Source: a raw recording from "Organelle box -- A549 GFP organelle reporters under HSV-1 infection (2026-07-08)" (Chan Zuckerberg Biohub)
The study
Live A549 human lung adenocarcinoma cells, each well carrying one GFP-tagged organelle marker, were left uninfected or infected with mCherry-tagged herpes simplex virus 1 at MOI 3 and imaged on a spinning-disk confocal. The collection allows organelles and cells to be compared with and without infection.

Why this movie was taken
It is one uninfected control field, from well A3, among 18 control and 32 infected fields with this marker. Four panels show the same field. Top left: GFP-TOMM70, mitochondrial outer membrane, maximum projection that may not span the cells' whole depth. Top right: label-free phase, one plane. Bottom left: the virus's mCherry channel, one plane; no virus was added here. Bottom right: Hoechst (DNA), one plane. There are only 7 frames, at 0, 3, 6, 9, 12, 15 and 18 h after virus was added to the infected wells, so cells can move, divide or detach unseen between frames. Scale 0.351 µm per pixel. Fluorescence is shown with gamma 0.7 and fixed contrast; the brightest parts can saturate. Bleaching, drift and focus are not corrected. Nobody chose this field for what it shows, so it may be uneventful.

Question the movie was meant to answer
Over 18 h without virus, what happens, if anything, to the mitochondria, nuclei, cell shape and cell number, as a baseline for the infected wells?

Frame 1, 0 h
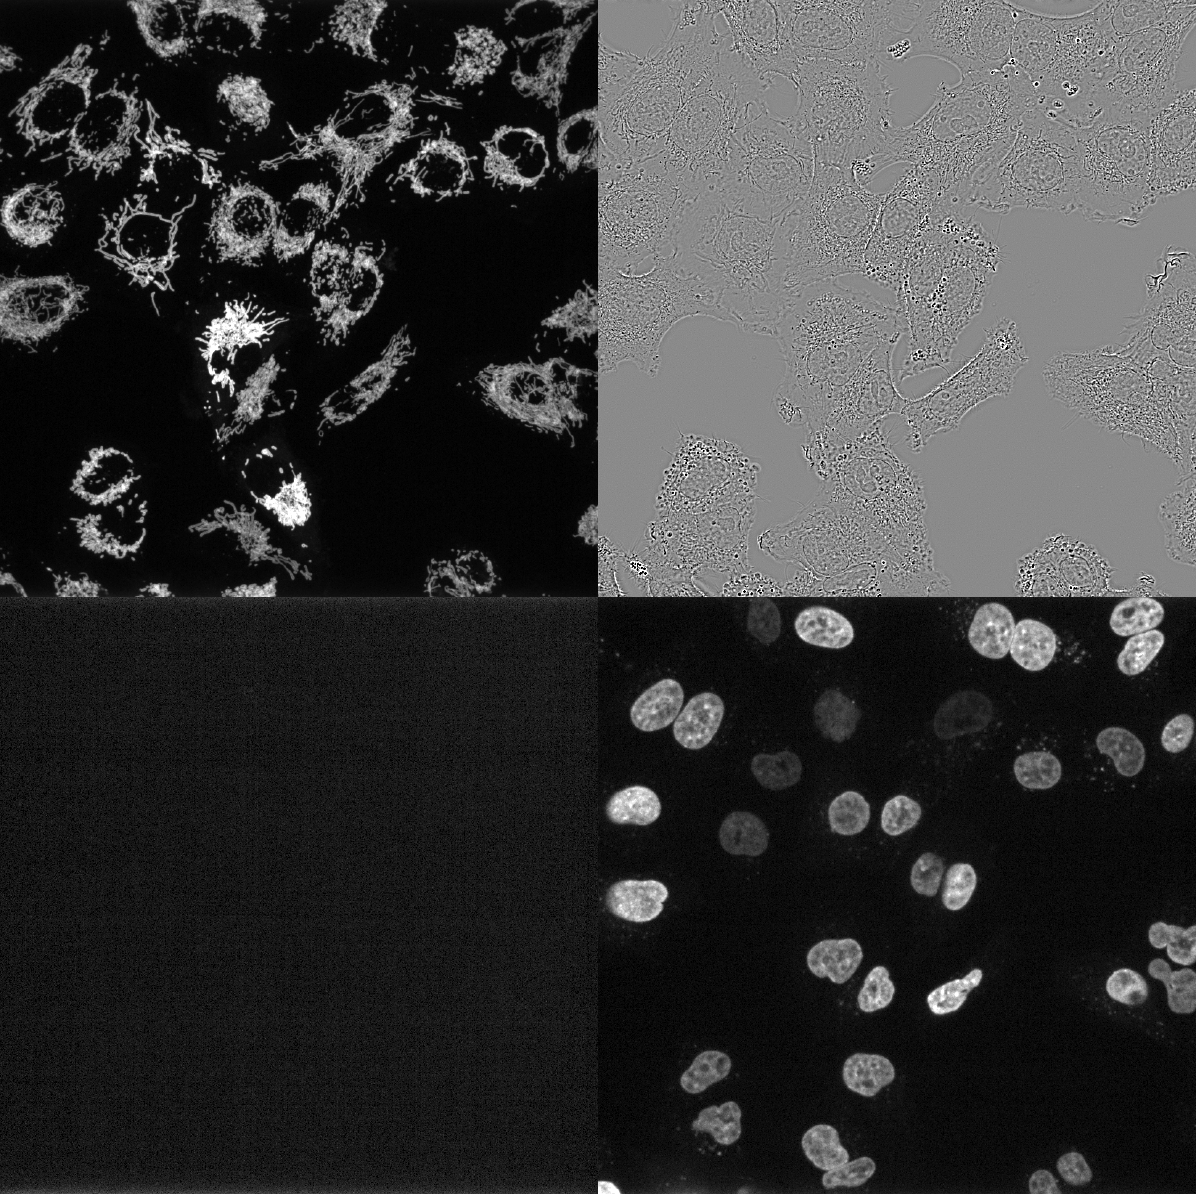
These A549 cells, an epithelial line from a human lung adenocarcinoma, are growing as a flat, still-incomplete sheet. Their mitochondria make ATP and are continually remodelled by fusion, fission and transport along microtubules. GFP-TOMM70, part of the import receptor system on the outer membrane, outlines each organelle but does not report membrane potential or respiration. The wider experiment asks how HSV-1 reshapes this system; this uninfected field shows what growth, migration and imaging do alone.

At 0 h the cells look viable: they are well spread, with thin margins bordering open substrate, and about 35 nuclei are interphase-like, with dark nucleolar areas and no obvious mitotic figures. Several are indented or lobed, which is common in this aneuploid line. Mitochondria gather around nuclei and extend outward as tubules, but cells differ, from long, sparse threads to dense networks or short pieces. Two very GFP-bright cells have mitochondria massed on one side of the nucleus, possibly because excess TOMM70 promotes clustering. Several nuclei stain weakly with Hoechst, two of them in cells with long, thread-like mitochondria; dye efflux, known in A549, or focal depth could explain the weak stain. The viral channel shows only background, as expected.

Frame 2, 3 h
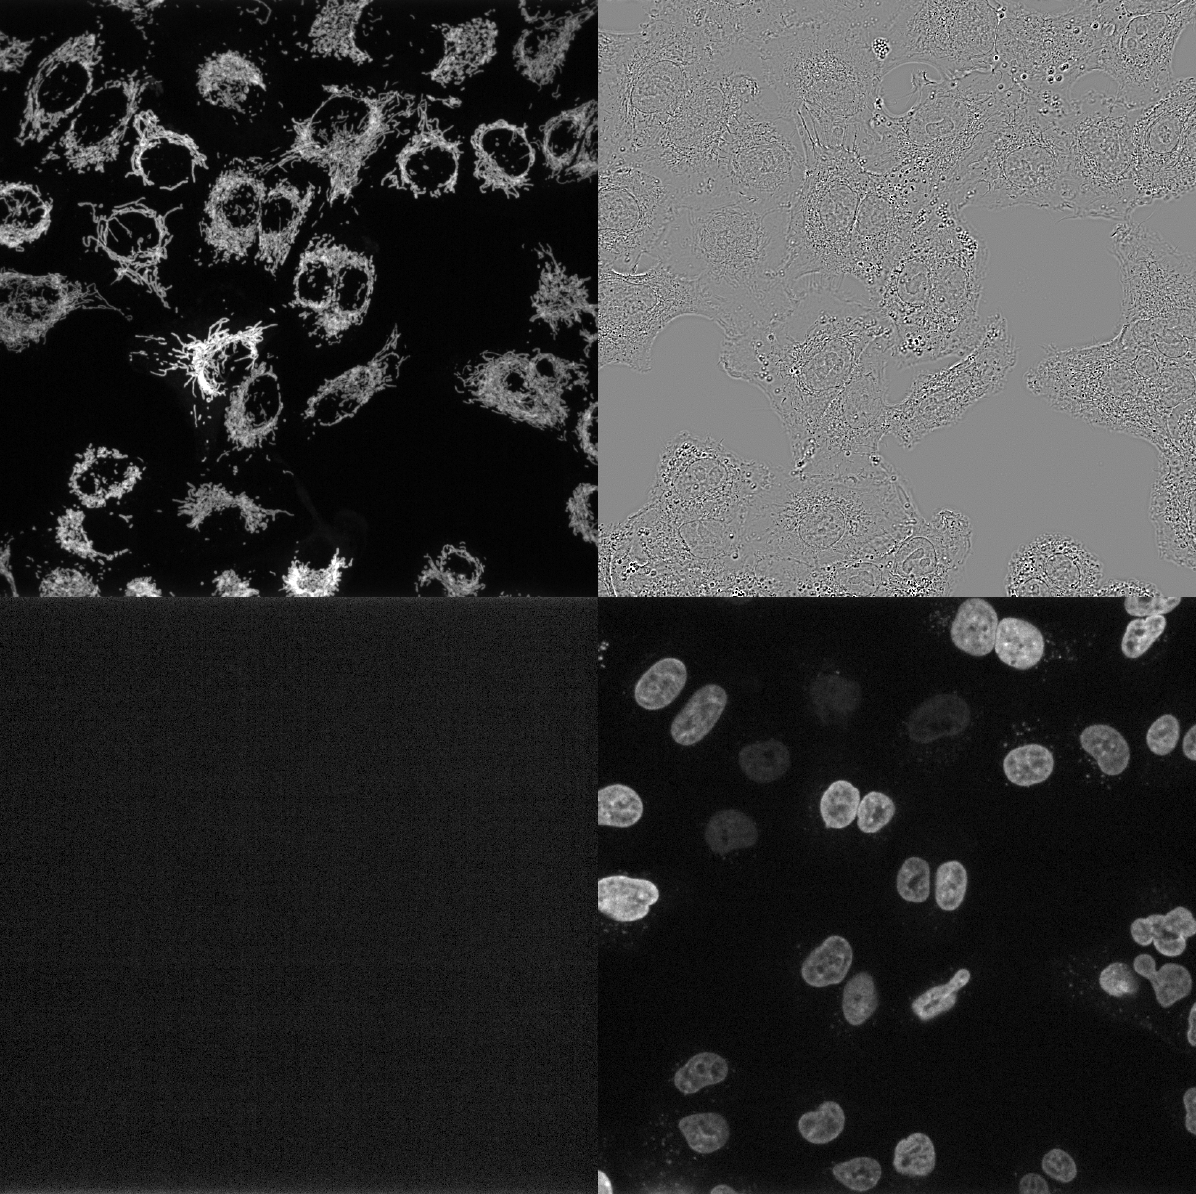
The cells are mainly migrating and respreading, carrying their mitochondria with them. One of the two GFP-bright cells has moved roughly 35 µm toward the neighbouring cells at the field edge, trailing a thin process of faint cytoplasmic signal. Its mitochondria are still massed ahead of the nucleus, on the side it moved toward, an arrangement reported in other migrating cancer cells that may supply ATP near the leading edge (PMC6609229). The other has advanced a broad margin into open substrate, and tubules now fan into it, probably along microtubules.

That unfolding, with GFP still bright, weakens my earlier suggestion that excess TOMM70 causes fixed clustering; polarity changes explain it better. Other cells keep their tubular networks, with no general fragmentation. Two close nuclei inside one mitochondrial envelope suggest a binucleate cell. An elongated cell's nucleus has become more pinched, perhaps by cytoskeletal force.

No mitosis or death is evident; nuclei lost or gained at the borders most likely reflect movement and slight field drift.

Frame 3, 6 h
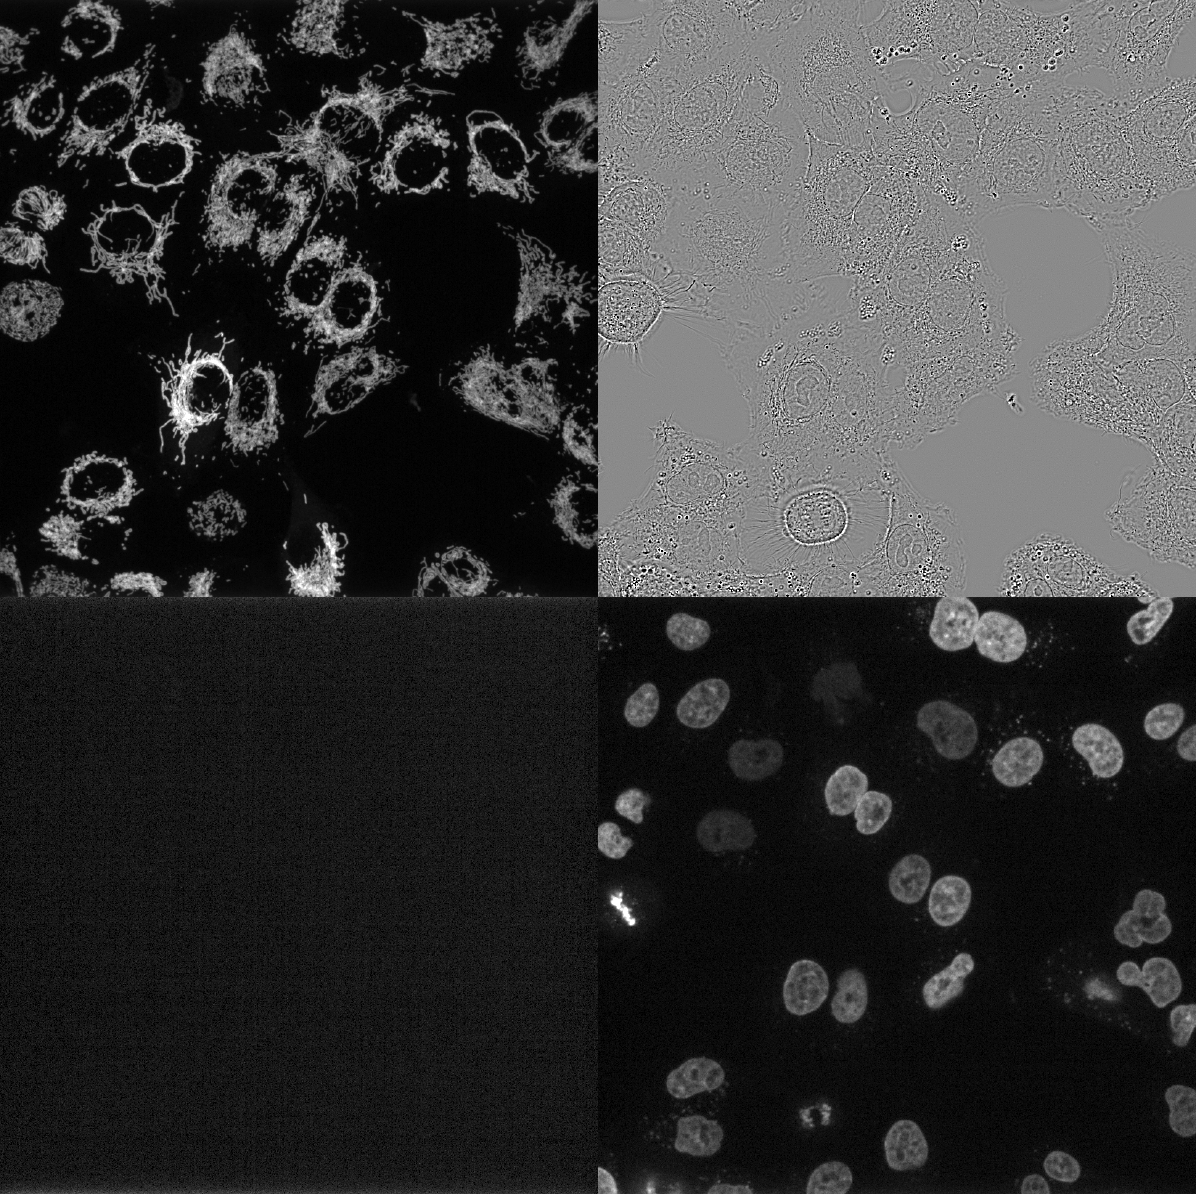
The sheet is now proliferating: several cells have entered or passed through mitosis since 3 h. At one edge, a cell that was spread with an interphase nucleus has rounded up on retraction fibres, its chromosomes compacted into a metaphase plate. Another rounded cell, below the centre, has a broken ring of condensed chromatin, probably prometaphase or a plate seen end-on. In both, mitochondria are short pieces scattered through the cell. In other cells, CDK1 activates the fission protein Drp1 at mitosis, helping share mitochondria between daughters (PMC7998912).

Two small adjacent cells with compact nuclei replace one edge cell, so it probably divided; their mitochondria are already tubular. A second division is likely near the upper corner.

The spread GFP-bright cell's mitochondria now encircle its nucleus, so its one-sided arrangement was temporary. The GFP-bright migrant at the lower edge keeps most of its mitochondria on one side. The suspected binucleate cell now shows two mitochondrial rings, making two neighbouring cells more likely. The pinched nucleus keeps its lobe although its cell has broadened, so elongation alone does not explain it.

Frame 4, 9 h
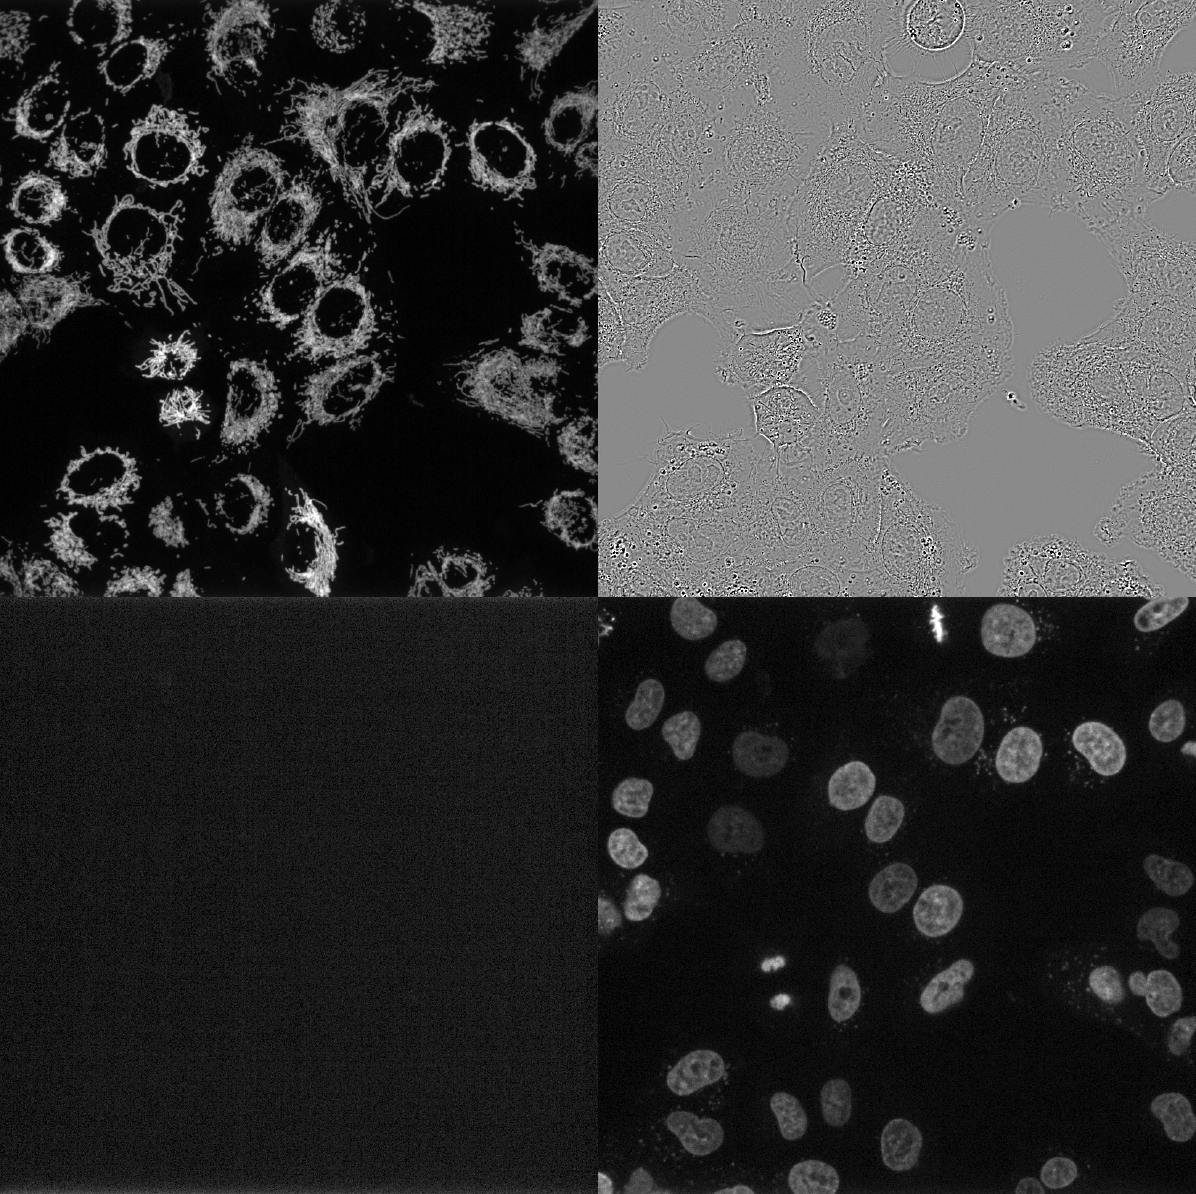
Division continues. The spread GFP-bright cell has gone from interphase to telophase since 6 h: two compact chromatin masses lie about 13 µm apart, each in its own daughter with a similar share of mitochondria. Those mitochondria are threads rather than scattered pieces, so they either refused quickly or never fragmented fully.

Both mitotic cells from 6 h have apparently completed division. Each has been replaced by two interphase nuclei, and the edge cell's daughters have flattened and rebuilt a tubular network. The earlier small pair now has larger nuclei ringed by mitochondria, supporting my reading of a division. Near the upper left, one large nucleus has probably given way to two, while a rounded cell at the upper edge has a metaphase plate and short, scattered mitochondria.

The GFP-bright migrant at the lower edge still holds most of its mitochondria on one side of the nucleus, now the side facing open substrate. Mitotic fragmentation is thus transient and local; there is no general fragmentation or evident death.

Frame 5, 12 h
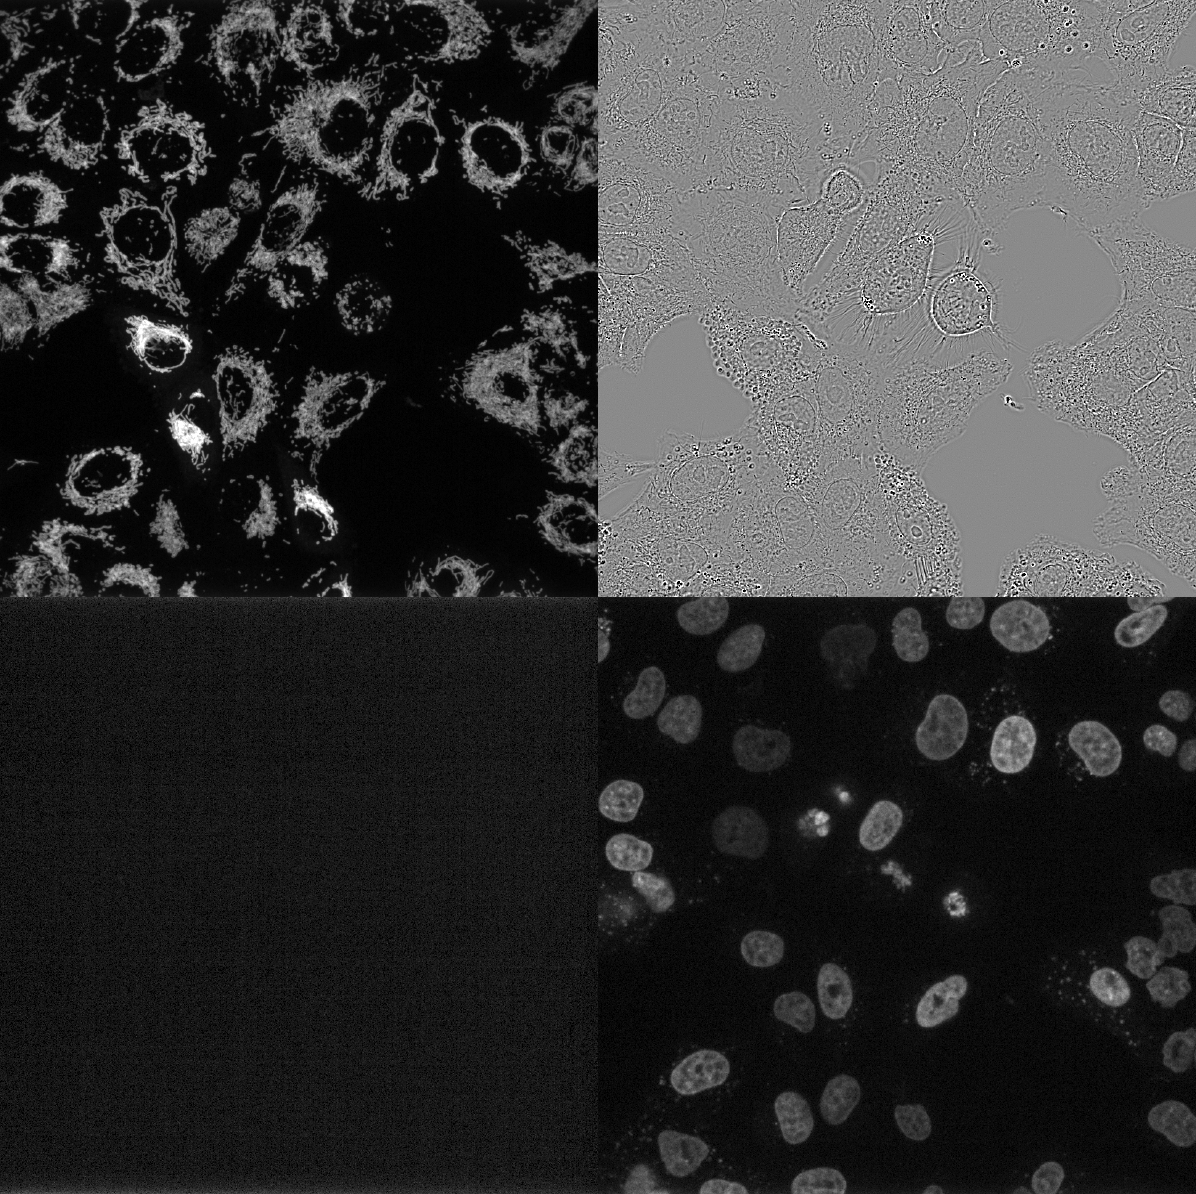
Proliferation continues, with a cluster of neighbours now dividing. Two adjacent interphase cells have withdrawn their broad margins and rounded up on retraction fibres, with irregular condensed chromatin suggesting prometaphase or early metaphase. Their mitochondria, tubular at 9 h, are now mostly short and scattered, especially in the rounder cell, which again ties fragmentation to mitosis.

Just above them, one nucleus has given way to two compact chromatin masses about 14 µm apart, each accompanied by mitochondria. This is probably late division, but the masses are unequal and the larger is clumpy; a tilted axis, chromosome missegregation or apoptosis remain possible.

The lower-edge GFP-bright migrant has very probably divided too: its nucleus has shrunk from about 270 to 155 µm², and a second GFP-bright cell now lies at the field border, with straight strands between them. The inner daughter's mitochondria cap its nucleus on the side away from its presumed sister. The upper-edge metaphase cell has apparently produced two interphase daughters. The other GFP-bright daughters have flattened, their nuclei about 25 µm apart with threadlike mitochondria packed beside or around them.

The two weakly stained, thread-rich cells remain dim, favouring a cell property such as dye efflux over focus. That property can change: another cell, dimmest at 0 h, has risen to the field's typical level while its nuclear edge stayed sharp.

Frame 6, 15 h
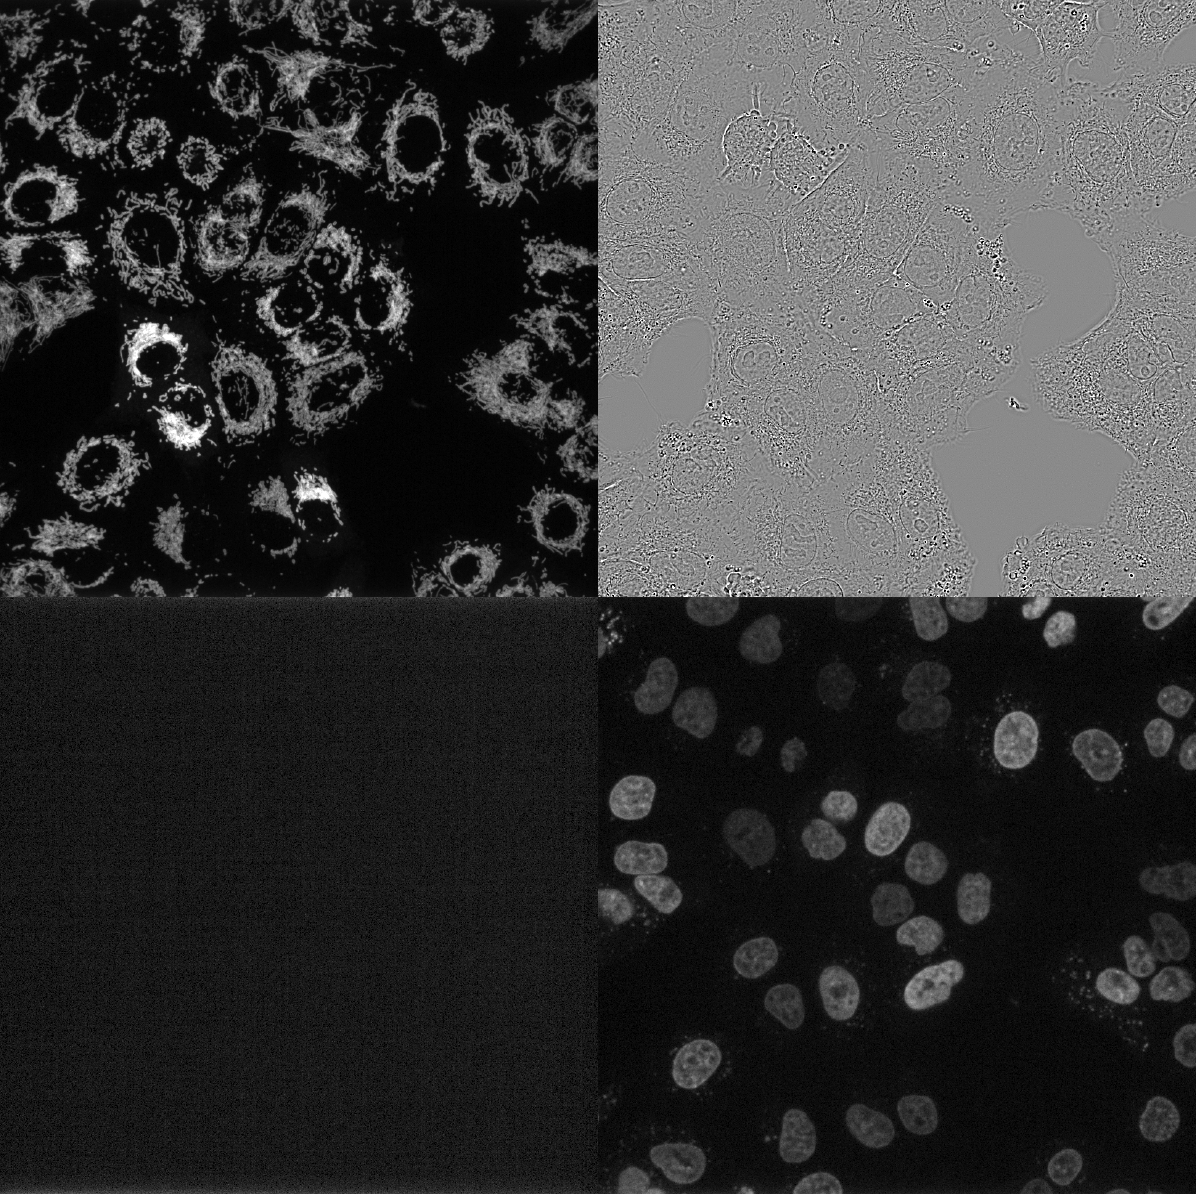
Division is enlarging the sheet. Both rounded prometaphase cells from 12 h have been replaced by four interphase nuclei; the daughters have flattened into the gap and rebuilt tubular mitochondria. The unequal chromatin masses above them are now two adjacent nuclei, still somewhat unequal, which favours late division over apoptosis. At the upper edge, another large nucleus has given way to a bright, compact pair.

A weakly stained cell has also divided: two small, compact nuclei about 16 µm apart lie in rounded daughters with retraction fibres and short mitochondria. A second dim nucleus has probably given way to two, one at the upper border. All these daughters are dim, so weak Hoechst may be inherited and does not mark arrested cells. Just beyond, one large nucleus has probably given way to two touching ones; they are dim although it had reached typical brightness, so staining also shifts within a lineage.

In several interphase cells, including two that did not divide, mitochondria now look shorter than at 12 h. This qualifies my earlier link to mitosis; metabolic or light stress is possible, but other cells retain long threads. The migrant's inner daughter has barely moved yet keeps its mitochondrial cap, so polarity does not require ongoing migration. No death is evident.

